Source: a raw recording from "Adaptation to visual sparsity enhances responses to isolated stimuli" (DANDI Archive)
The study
The authors image genetically targeted neurons of the motion-vision pathways in the optic lobe of living, head-fixed Drosophila viewing light and dark patterns, and ask how these neurons adapt to stimulus sparsity, that is, whether contrast changes are rare and isolated or dense.

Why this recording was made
It is one of many in the collection, not chosen for what it shows, and may be uneventful. It films Mi1 neurons (ON-pathway medulla cells) in a 2-7-day-old female (+;+;ArcLD_R19F01) expressing the voltage sensor ArcLight, which dims slightly on depolarisation. Excitation 930 nm, one plane. Top: fluorescence. Bottom: change from each pixel's clip median (grey none, white brighter, black dimmer). The clip is the first minute (0 to 59.62 s, 156 frames) of 15 min; 5 raw frames are averaged per frame, at a stated 13 raw frames/s (the file also gives 3), so fast signals are blurred. Background was subtracted and both panels smoothed, the bottom more. Stimuli and their times, and the scale, are not recorded. Speckle is photon noise; paired black and white edges may be tissue motion; faint stripes may be stray stimulus light. Bleaching and remaining motion were not corrected.

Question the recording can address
Does Mi1 fluorescence change during this minute, where and when, and can any change be told apart from noise or motion?

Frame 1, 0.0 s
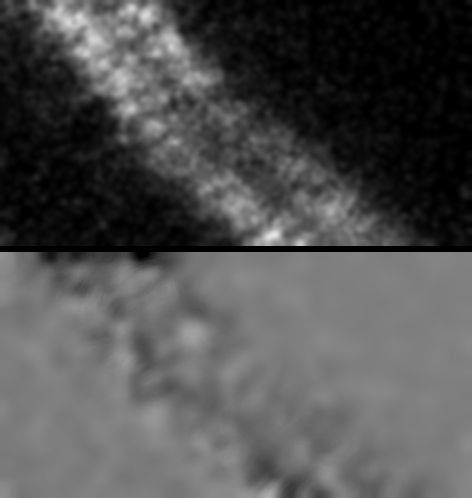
Mi1 cells are columnar neurons, roughly one per column of the medulla, so each samples about one point of the visual field. In other work, brightening hyperpolarises the lamina neuron L1, which reduces its inhibitory glutamate release and, with GABAergic inhibition also shaping the response, lets Mi1 depolarise [PMC6845231]; Mi1 then excites direction-selective T4 dendrites, probably with acetylcholine, in layer M10 [PMC5435463]. Mi1 signals mostly with graded voltage, so ArcLight in its membrane should dim slightly when a cell sees light increments and brighten when it hyperpolarises. The experiment asks whether these responses adapt when contrast changes are rare rather than dense.

Here the arbors of many neighbouring Mi1 cells merge into an oblique band with two brighter strata around a dimmer core, fitting neurites that branch in particular medulla layers and run sparsely between them. Which layers these are is uncertain without a scale; single cells cannot be separated.

Relative to the clip median, the band is a patchwork of brighter and dimmer spots, but averaged over all arbors it is about 7% dimmer. The arbors lie close to their usual place in the plane, so sideways movement does not explain this. A different depth or a different resting voltage could; one frame cannot decide, and it shows no identifiable visual response.

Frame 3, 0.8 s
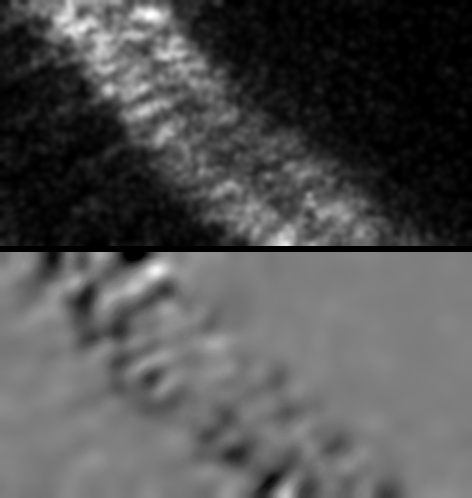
The Mi1 arbors were displaced with the medulla between 0.4 and 0.8 s, sliding along its layers toward the dimmer end of the band, and their shared fluorescence did not change. At 0.4 s the arbors were still near their starting place, with weak, scattered deviations from the median. By 0.8 s they had moved by roughly a tenth of the band's thickness, giving strong bright and dark stripes side by side. A depolarising column should dim along its own neurites without a matching bright stripe beside it, and the band as a whole stays about as bright as before, so this is tissue shifting.

The stripes run across the band, along the expected column axis, whereas the movement ran along the layers. Smear would therefore draw the texture out the other way, so they are more likely columnar neurites slid past their usual places. Similar faint streaks in the dark tissue beside the band are probably thin processes. In other head-fixed fly recordings, head muscles, proboscis or body movements jolt the brain this quickly; the cause here is unknown. A local ArcLight response would be hidden beneath this motion.

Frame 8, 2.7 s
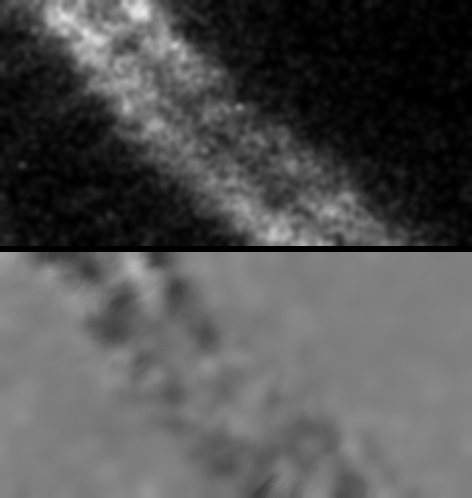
The medulla sat in a displaced position for about 1.5 s and then sprang back, so the Mi1 arbors moved without a demonstrable change in voltage. The same bright and dark pairs hold their places from 0.8 to 2.3 s, varying in strength, then almost vanish by 2.7 s as the arbor band returns toward, and slightly past, its usual place. A sustained offset with an abrupt, one-frame release suits a held posture or muscle contraction in the fly, although the cause is not visible. Bright patches beside dark ones argue against a shared ArcLight response.

The streaks recur in place, and thin processes reach beyond the band at 1.5 s, as expected of columnar neurites lying in the plane. At 2.7 s the arbors look softer along their layers, probably because the return took place while that frame was being collected.

After the return, faint dim patches remain in both strata. The band as a whole is no dimmer than it was before and during the displacement, so these patches need no depolarisation; imperfect realignment or blur explains them.

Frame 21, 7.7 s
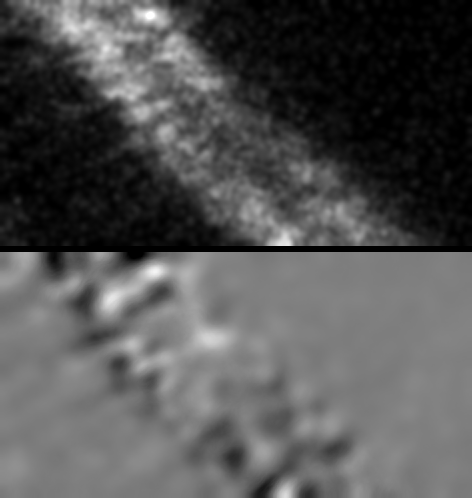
The medulla keeps moving along its layers between a few recurring positions, while the Mi1 arbors slowly brighten as a whole. The neat bright and dark pairs are back by 3.5 s, weaken at 5.4 s, strengthen at 6.2 s, nearly vanish at 6.9 s and return at 7.7 s, so the release at 2.7 s was only a brief pause. Compared with 2.7 s, bright arbor spots in both strata have slid together toward the dimmer end of the band. That shift would pair brightening with dimming across columns, as seen here. Repeated muscle contractions in the fly probably move the brain, but no muscle is visible.

The darkness beyond the arbors turns grainy at 4.2 s and smooth again after 5.8 s, probably because stray light from a stimulus reached the detector. The arbors dip by about 3% as the grain appears and are brighter once it has gone, the sign expected if light depolarises Mi1, but a slow rise of about 5% across these seconds, perhaps a change in depth, overlaps it.

One patch in a stratum brightens by 7.7 s with only a weak dark partner. Local hyperpolarisation could do this, but a bright arbor sits at the same spot and probably moved there.

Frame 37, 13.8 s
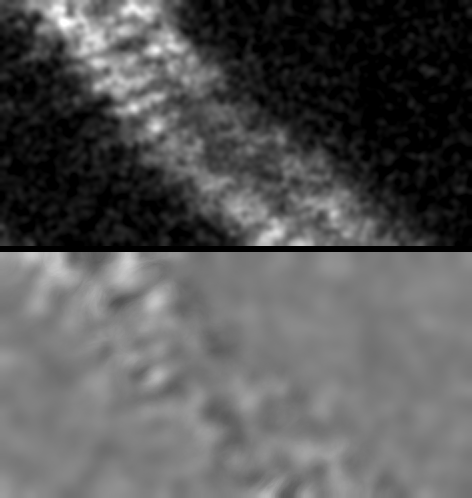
The medulla stayed displaced for about six more seconds, moving a little farther at first and then easing back, while the Mi1 arbors brightened as a whole. The bright and dark pairs are strongest near 10 s, when the shift is about a sixth of the band's thickness, weaken by 12.7 s and are mostly gone by 13.8 s, as arbor spots in both strata slide back along the layers. A slowly relaxing muscle or settling brain would fit, though the cause is unseen.

The patch I considered as possible local hyperpolarisation stretches into a line across the band at 8.8 s, then disappears with the displacement, so it is probably a Mi1 process shifted into that spot.

The background grain I take for stray stimulus light returns at 8.5–10.0 s and again from 12.3 s. The arbors step up by about 4% at 10.4 s, when the grain ends, and drop by about 4% at 12.3 s, when it restarts, with much smaller changes in position. Both signs fit Mi1 hyperpolarising to light-off and depolarising to light-on. A slower rise of about 5% from 7.7 to 13.8 s lies beneath them; a change in depth is likelier for that, and it is the opposite of bleaching.

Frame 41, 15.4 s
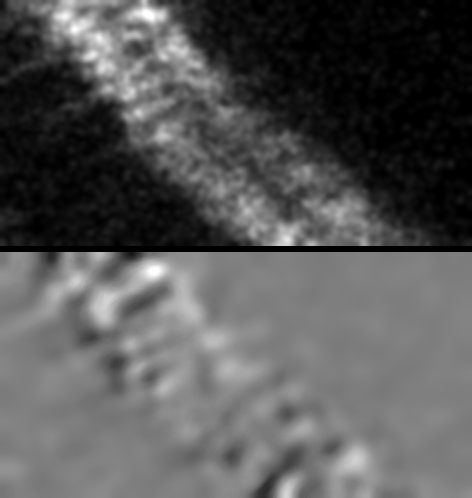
The Mi1 arbors brighten together while the medulla rests, and then the medulla jumps at 15.4 s. The background grain ends just after 14.2 s, and by 14.6–15.0 s the arbors are about 4% brighter than at 13.8 s, although their position changes by very little. Shared brightening without movement is what ArcLight should show if Mi1 hyperpolarises when light goes off. It looks patchy because arbor density and noise vary. Bleaching cannot cause a rise; a small change in depth could contribute.

At 15.4 s bright spots in both strata shift together, mostly along the layers toward the dimmer end and slightly across them: one border of the band gains a broken dark rim while the opposite border brightens. Voltage changes in the cells would not move both borders the same way. A muscle contraction probably pushed the brain, but its source is unseen.

A thin process reaching the band from the darker neuropil beside it, barely visible earlier, also becomes clear at 15.4 s. It is probably a Mi1 neurite brought into the plane, though the jolt could have stretched its image.

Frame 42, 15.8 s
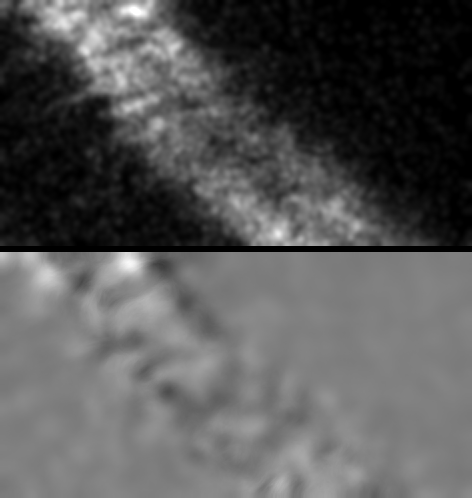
The medulla swings back to its resting position within about 0.4 s, carrying the Mi1 arbors with it. Bright arbor spots in both strata move together, mostly back along the layers, and overshoot very slightly across them: the dark rim switches to the opposite border of the band from 15.4 s. Depolarisation of Mi1 would not switch the rim between borders, whereas reversing tissue displacement would. The fly's brain probably recoiled after a brief push, although a second muscle contraction in the opposite direction is equally possible.

The upper of the thin processes beside the band fades just as quickly. That favours a neurite passing briefly through the plane, so the tissue probably moves in depth too.

The arbors remain about 2% brighter than their median, as at 15.4 s, but less bright than at 15.0 s, although their position in the plane is nearly restored. The fall could be Mi1 recovering from a transient hyperpolarisation, but a change in depth during the jolt cannot be separated from it.

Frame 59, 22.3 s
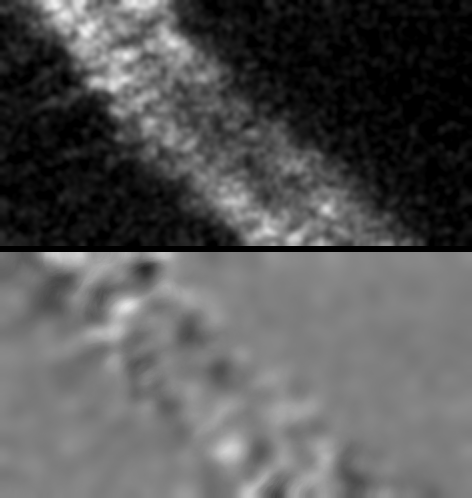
The medulla continues to drift and jolt by small amounts, and the Mi1 arbors twice dim together when the background turns grainy. Bright and dark pairs are strong at 16.9 s, softer at 18.1 s, rearranged into a row of bright spots along one stratum at 19.2 s, nearly gone at 20.0 s, then back in new arrangements at 21.2 and 22.3 s. Repeated muscle activity in the fly probably drives this, though none is visible.

The grain, probably stray stimulus light, is present at 16.5–18.1 s and 20.4–21.9 s, and the arbors are on average about 3% dimmer in each of these periods than in the smoother seconds beside them. The clearest step is between 20.0 and 20.4 s: mild, mostly unpaired brightening gives way to a loss of about 6% as grain appears, while the arbors barely move. Focus alone fits a change timed to the light poorly; ArcLight reporting Mi1 depolarisation fits well, and partial recovery by 20.8 s fits a transient response.

At 22.3 s two compact dim patches have no obvious bright partners. Locally depolarised Mi1 cells could look like this, but the patches appear with a new displacement.

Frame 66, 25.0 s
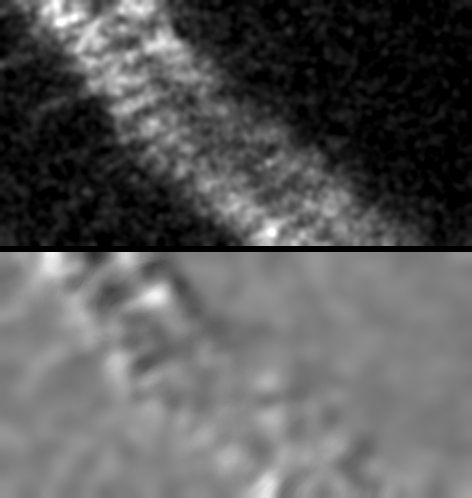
The Mi1 arbors brighten together for about a second after the background grain fades at 22.3–22.7 s, then lose that brightness while the medulla is fairly steady. They are about 5–6% above their median at 22.7–23.1 s and near it by 23.8 s. Movement in the plane is small over this time, so brief hyperpolarisation of Mi1 at light-off, followed by recovery, is a good candidate; movement in depth remains possible. The decline comes before the grain returns at 24.6 s, so it is not a response to the next light. At 24.6 s a further drop accompanies the grain, but the arbors have recovered by 25.0 s while it continues.

The bright and dark pairs remain strong at 22.7 s, soften at 23.1 s and stay weak from 23.8 to 24.6 s. By 25.0 s one border of the band has a dark rim while the opposite border brightens, as expected if the arbors shift slightly together across the layers. A renewed muscle contraction probably pushed the brain, though none is visible.

The two compact dim patches of 22.3 s are gone by 22.7 s as the surrounding arbor pattern rearranges, so moving tissue now looks likelier for them than local depolarisation.

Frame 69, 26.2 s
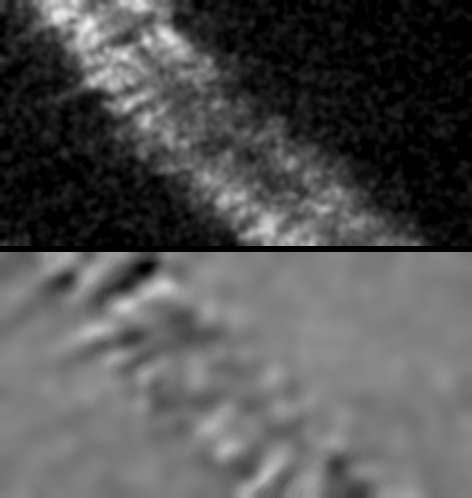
The medulla eases from the 25.0 s push and is then displaced again by 26.2 s, mainly along its layers toward the brighter end of the band. The dark rim at one border of the band is still present but softer at 25.4 s and mostly gone by 25.8 s. By 26.2 s, slanted bright and dark pairs alternate from column to column instead, as if neighbouring columnar neurites had slid past their usual places. In the first seconds the arbors were displaced the opposite way, toward the dimmer end, so this is a different position and not a return to that one. One pair extends past the band along a thin process, where no broad arbor lies, which also fits a shifted neurite. Muscle activity in the fly is the probable cause, not visible.

The background stays grainy throughout, so the stimulus light was probably on, and the arbors dim as a whole by about 7% from 25.4 to 26.2 s. Mi1 depolarisation has this sign. However, half of the drop coincides with the new displacement, and small dim patches inside the arbors at 25.8 s are rearranged within one frame, so a change in depth could supply much of it.

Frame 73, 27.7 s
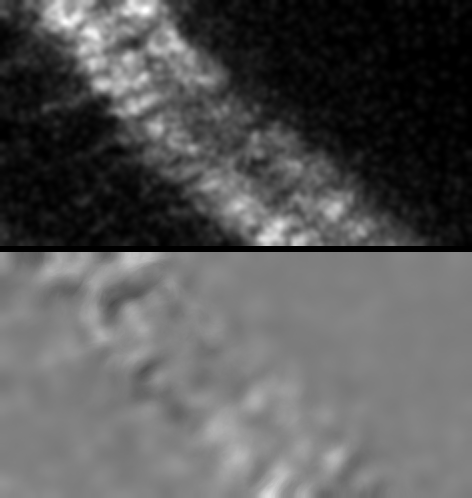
The Mi1 arbors brighten together by about 7% between 26.2 and 26.5 s, just as the background grain disappears, while the medulla is still displaced. The slanted bright and dark pairs persist in altered form, so the arbors moved little while they brightened. This has the sign expected of Mi1 hyperpolarising, or ceasing to be depolarised, when light goes off; the displaced tissue may also have changed depth.

The medulla then leaves its displaced position in steps. The pairs soften at 26.9 s, a broken dark rim appears along one border at 27.3 s, suggesting a brief shift across the layers, and by 27.7 s it is gone. Over the whole interval, bright arbor spots slide together along the layers, as a relaxing muscle or recoiling brain would produce, though neither is visible.

By 27.7 s the arbors look crisper and a thin process beside the band is clear again, so steadier tissue or a different depth is likely. Mild brightening with few dark partners remains in both strata toward the dimmer end of the band. The arbors as a whole also stay about 3% above median with the background smooth, so sustained hyperpolarisation could contribute as well as focus.

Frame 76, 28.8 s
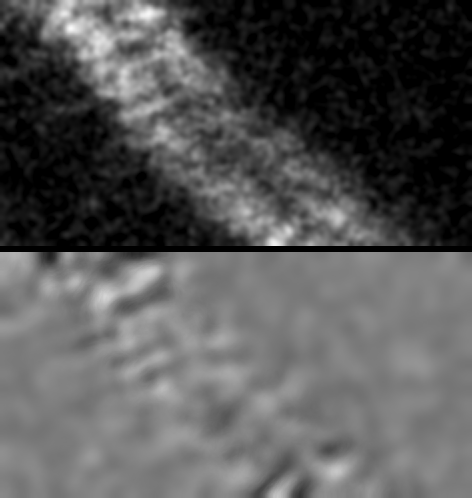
The Mi1 arbors dim together by about 7% between 28.1 and 28.5 s, as the darkness beyond them turns grainy and before the medulla slips away. Mild, mostly unpaired brightening at 28.1 s gives way to dim patches in both strata at 28.5 s, when the arbors are still close to their resting position. If the grain is stray stimulus light, this is the sign and timing expected of ArcLight reporting Mi1 depolarisation to a light increment. It is patchy, as a small signal seen through uneven arbors and noise would be, and repeats the step at 20.4 s, so displacement alone now explains it poorly.

By 28.8 s the medulla has slipped along its layers toward the dimmer end of the band. Arbor spots in both strata shift the same way, and slanted bright and dark pairs return at both ends, as neighbouring Mi1 processes sliding past their usual places would produce. Renewed muscle activity is the probable cause, though unseen. Bright patches are back and the mean brightness has partly recovered while the grain continues, which could be a transient response ending or the new position; the two cannot be separated here.

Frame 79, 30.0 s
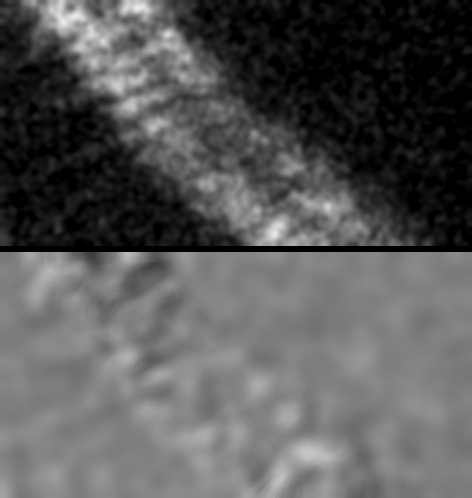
The medulla slides back along its layers from the 28.8 s slip by 29.2 s, and by 30.0 s has probably gone slightly past rest, toward the brighter end of the band, carrying the Mi1 arbors with it. Bright arbor spots and rung-like processes in both strata move the same way, and at the brighter end a strong bright patch from 28.8 s becomes an oval dim one at nearly the same site. Depolarisation could dim that spot, but it also gains bright and dark neighbours as the arbors shift, so a dense arbor leaving is likelier. A relaxing or opposing muscle is the probable cause, unseen.

The background stays grainy from 29.2 to 30.0 s, so the light is probably still on. The arbors as a whole remain about 3–7% dimmer than at 28.1 s, but brighter on average than in the first grainy frame at 28.5 s. A response strongest at light onset and weaker afterwards would look like this, and Mi1 is expected to signal changes in light more than steady light. Two compact bright patches at 30.0 s coincide with arbor spots, so local hyperpolarisation is not established.

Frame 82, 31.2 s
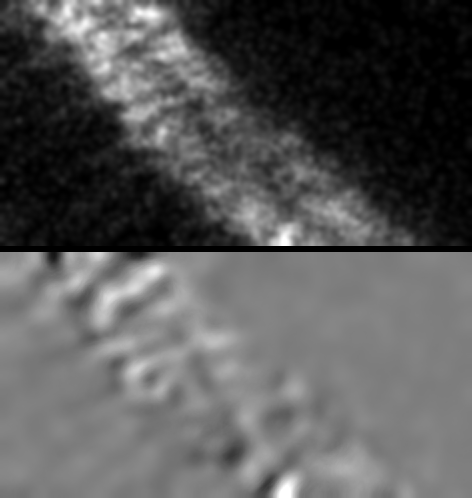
The Mi1 arbors brighten together as the background grain fades, while the medulla begins another slip along its layers toward the dimmer end of the band. The darkness beyond the arbors is grainy at 30.0 s, less so at 30.4 s and smooth at 30.8 s, and the arbors rise over the same frames by about 4%, with mostly unpaired brightening in both strata at 30.8 s. If the stray light has gone, Mi1 should hyperpolarise and ArcLight brighten, so sign and timing fit, as after the earlier grainy periods. The movement begins at the same time and probably adds to it.

By 31.2 s strong pairs have replaced the even brightening, spots in both strata have slid together, and a bright and dark pair at the dimmer end has swapped sides since 30.8 s. A dark rim also leaves one border after 30.4 s, so there is a small component across the layers, but the movement is mainly along them. Mi1 voltage would not reverse such pairs; a tissue shift would, probably driven by unseen muscle activity.

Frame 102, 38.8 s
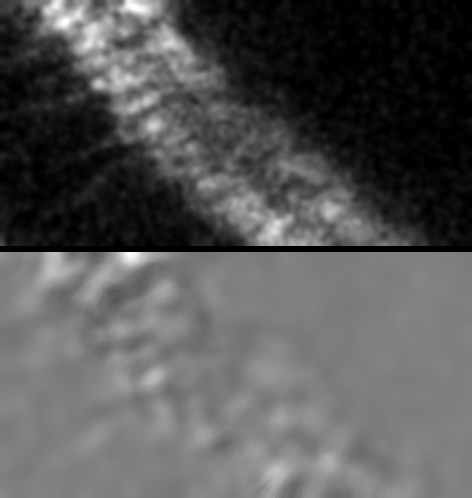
The medulla stays slipped toward the dimmer end of the band for about 6.5 s, and within this long offset the Mi1 arbors dim twice as the background turns grainy. The main bright and dark pairs at the brighter end persist through 37.7 s with modest changes in shape, then mostly fade between 37.7 and 38.8 s as arbor spots slide back along the layers. A sustained muscle contraction or posture could hold the brain this way, though neither is visible. Thin processes beside the band are clear again at 38.8 s, probably neurites back in the plane.

The grain, probably stimulus light, is present from 32.7 to 34.2 s and from 36.5 to 38.1 s. The arbors average about 3–5% dimmer in these periods than just before and after. At 36.5 s they lose about 5% as the grain appears, with almost no change in position, and at 34.6 s they regain about as much as it ends. The dim patches toward the dimmer end at 32.3 and 35.0 s, without full grain, are part of the displacement, but the shared steps follow the light better than movement. Light-evoked Mi1 depolarisation is therefore likely, with depth change a possible contributor.

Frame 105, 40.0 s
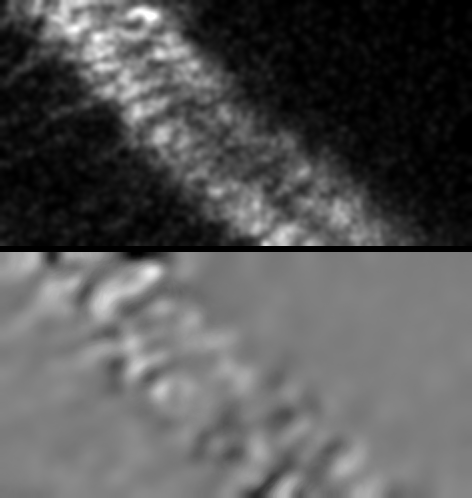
The medulla stays fairly close to rest until 39.6 s, then slips along its layers toward the dimmer end of the band by 40.0 s, carrying the Mi1 arbors with it. Compact arbor spots in both strata move the same way, and a curved, bright process enters more fully from the cut brighter end. There it leaves a dark patch where it lay at 38.8 s and a long bright one beside it, which displacement explains better than opposite voltage changes in adjacent neurites. Renewed muscle activity probably drives the slip, though unseen.

The arbors look softer at 39.2 and 39.6 s, then their rungs and the thin processes beside the band sharpen at 40.0 s. Movement in depth or steadier tissue probably contributes, and could explain why brightening outweighs dimming at the brighter end; local hyperpolarisation is not excluded. Scattered dim patches at 39.6 s are weak and rearranged by the next frame, so they do not establish depolarisation.

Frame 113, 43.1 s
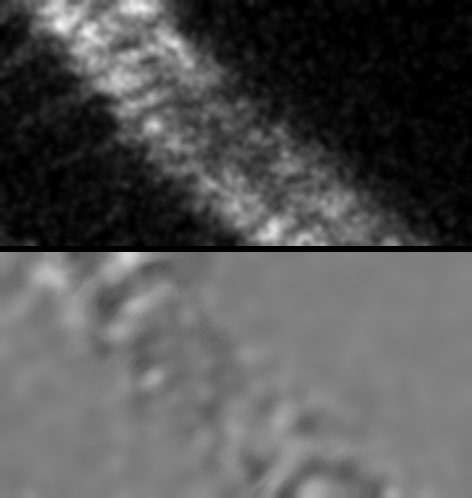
The medulla holds its slipped position for about two seconds, and in that steady stretch the Mi1 arbors dim together as the background turns grainy. The long bright patch and its dark neighbours at the brighter end keep their places through 41.9 s. The grain builds from 40.4 s and is clear from 40.8 to 42.3 s, and the arbors fall by about 3% from 40.4 to 40.8 s and remain 2–3% below median until the grain goes. Because position hardly changes, this is a good test, and the result has the sign of ArcLight in Mi1 cells depolarised by light. The dim patches look deepest toward the dimmer end, but the mean fall is broader.

Around 42.7 s the medulla jolts and returns close to rest by 43.1 s, as bright arbor spots move toward the brighter end. At 42.7 s the rungs blur into streaks along the layers, as rapid sliding within one averaged frame would produce. A held muscle contraction that releases is the probable cause, unseen. The arbors brighten by about 5% at 42.7 s as the grain ends, but lose most of it by 43.1 s with the background still smooth. That loss accompanies the return, so displacement or depth is likelier than depolarisation.

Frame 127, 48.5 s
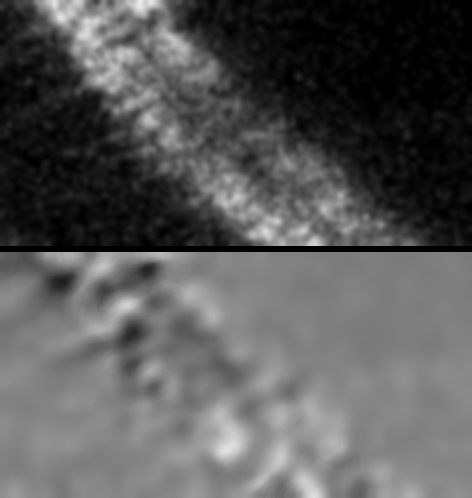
The medulla stays near rest until about 44.6 s, drifts slightly toward the dimmer end, then is jolted back along its layers by 45.8 s with a small shift across them, and passes through new positions. At the brighter end, the outer border of one stratum is dark at 45.8 s but partly bright by 48.5 s, which suggests recoil or an opposing push, probably muscular but unseen. Thin processes beside the band fade, one leaving a dark streak, so the plane has probably changed depth too.

Grain returns from 44.6 to 46.5 s, probably stimulus light. The Mi1 arbors dim by about 4% at 44.6 s, at both ends of the band and while still close to rest, then recover within a frame or two as the grain persists. A brief depolarisation at light onset would do this. When the grain ends they brighten again, to about 6% above median at 47.3 s, as expected at light-off, though the arbors are moving.

Toward the dimmer end, extra brightening is already present at 46.5 s, with the light apparently still on, and persists to 48.5 s while the brighter end falls below median. A tilt that changes focus differently at the two ends is likelier for that than voltage.

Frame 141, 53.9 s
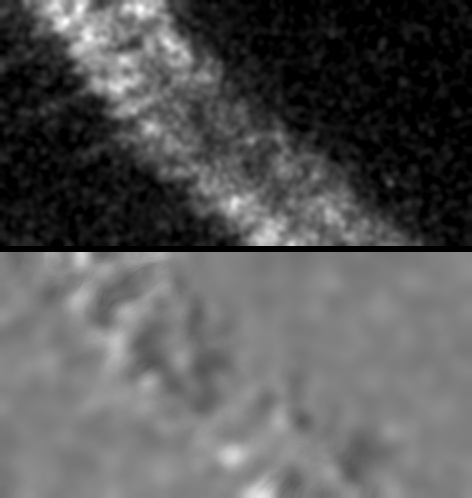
The medulla eases out of its 48.5 s displacement by 49.2 s and then stays fairly steady, making this a better test of Mi1 voltage. The strongest dark patches at the brighter end fade, while a persistent bright spot in one stratum and a dark patch near the cut end largely keep their places through 53.9 s.

The Mi1 arbors dim by about 3% at 48.8 s as the background turns grainy, recover by 49.2 s, and are brightest at 51.2 to 51.9 s, when the background is smooth. They are broadly dimmer, by about 5%, at 53.1 to 53.9 s, when it is grainy again. If grain marks stray stimulus light, both changes have the direction expected of ArcLight in Mi1 cells that depolarise to light and hyperpolarise when it goes off, and they continue a pattern that has recurred about every four seconds since 4.2 s.

Not all of it follows the light. The main fall comes at 52.3 s, one or two frames before the grain, together with a small slip of the arbors, and the dim patches move from the brighter end into the core and far stratum by 53.9 s. Thin processes beside the band also sharpen at 51.2 s and later fade, so depth change probably contributes.

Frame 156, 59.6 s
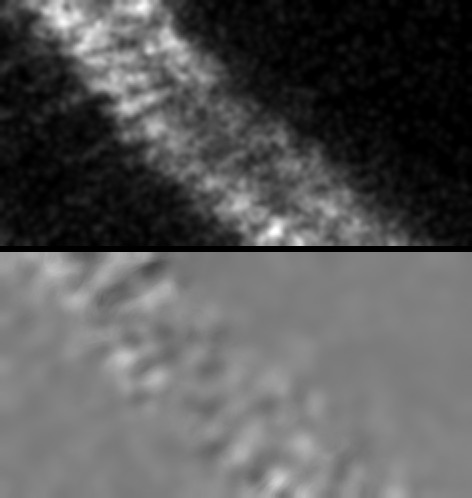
Mi1 arbors stay closer to their resting position than in most of the minute, and their fluorescence follows the presumed stimulus light. They are about 6% above median from 55.0 to 56.2 s, when the background is smooth, dip to about 3% below it at 56.9 s, as the grain returns, partly recover by 57.3–58.1 s while it persists, and are brighter again at 59.2–59.6 s. Part of the fall has already occurred at 56.5 s, before the grain, so movement or depth probably adds to it. The patches are mixed at 54.6, 57.7 and 58.5 s, but their average remains below that of the smooth seconds. A compact bright spot in one stratum and an elongated dark gap between rungs recur in both conditions, so these are probably residual shifts of processes rather than voltage.

Across the minute, medulla movement dominates the local pattern, but beneath it the arbors dim by about 3% in grainy periods and brighten when they end. Grain alternates about two seconds on and two off, and the dimming is strongest at onset. A light-evoked, partly transient Mi1 depolarisation is the likeliest reading. Stimulus times are not recorded, so it remains an inference, and adaptation to sparsity cannot be established from this regular sequence.

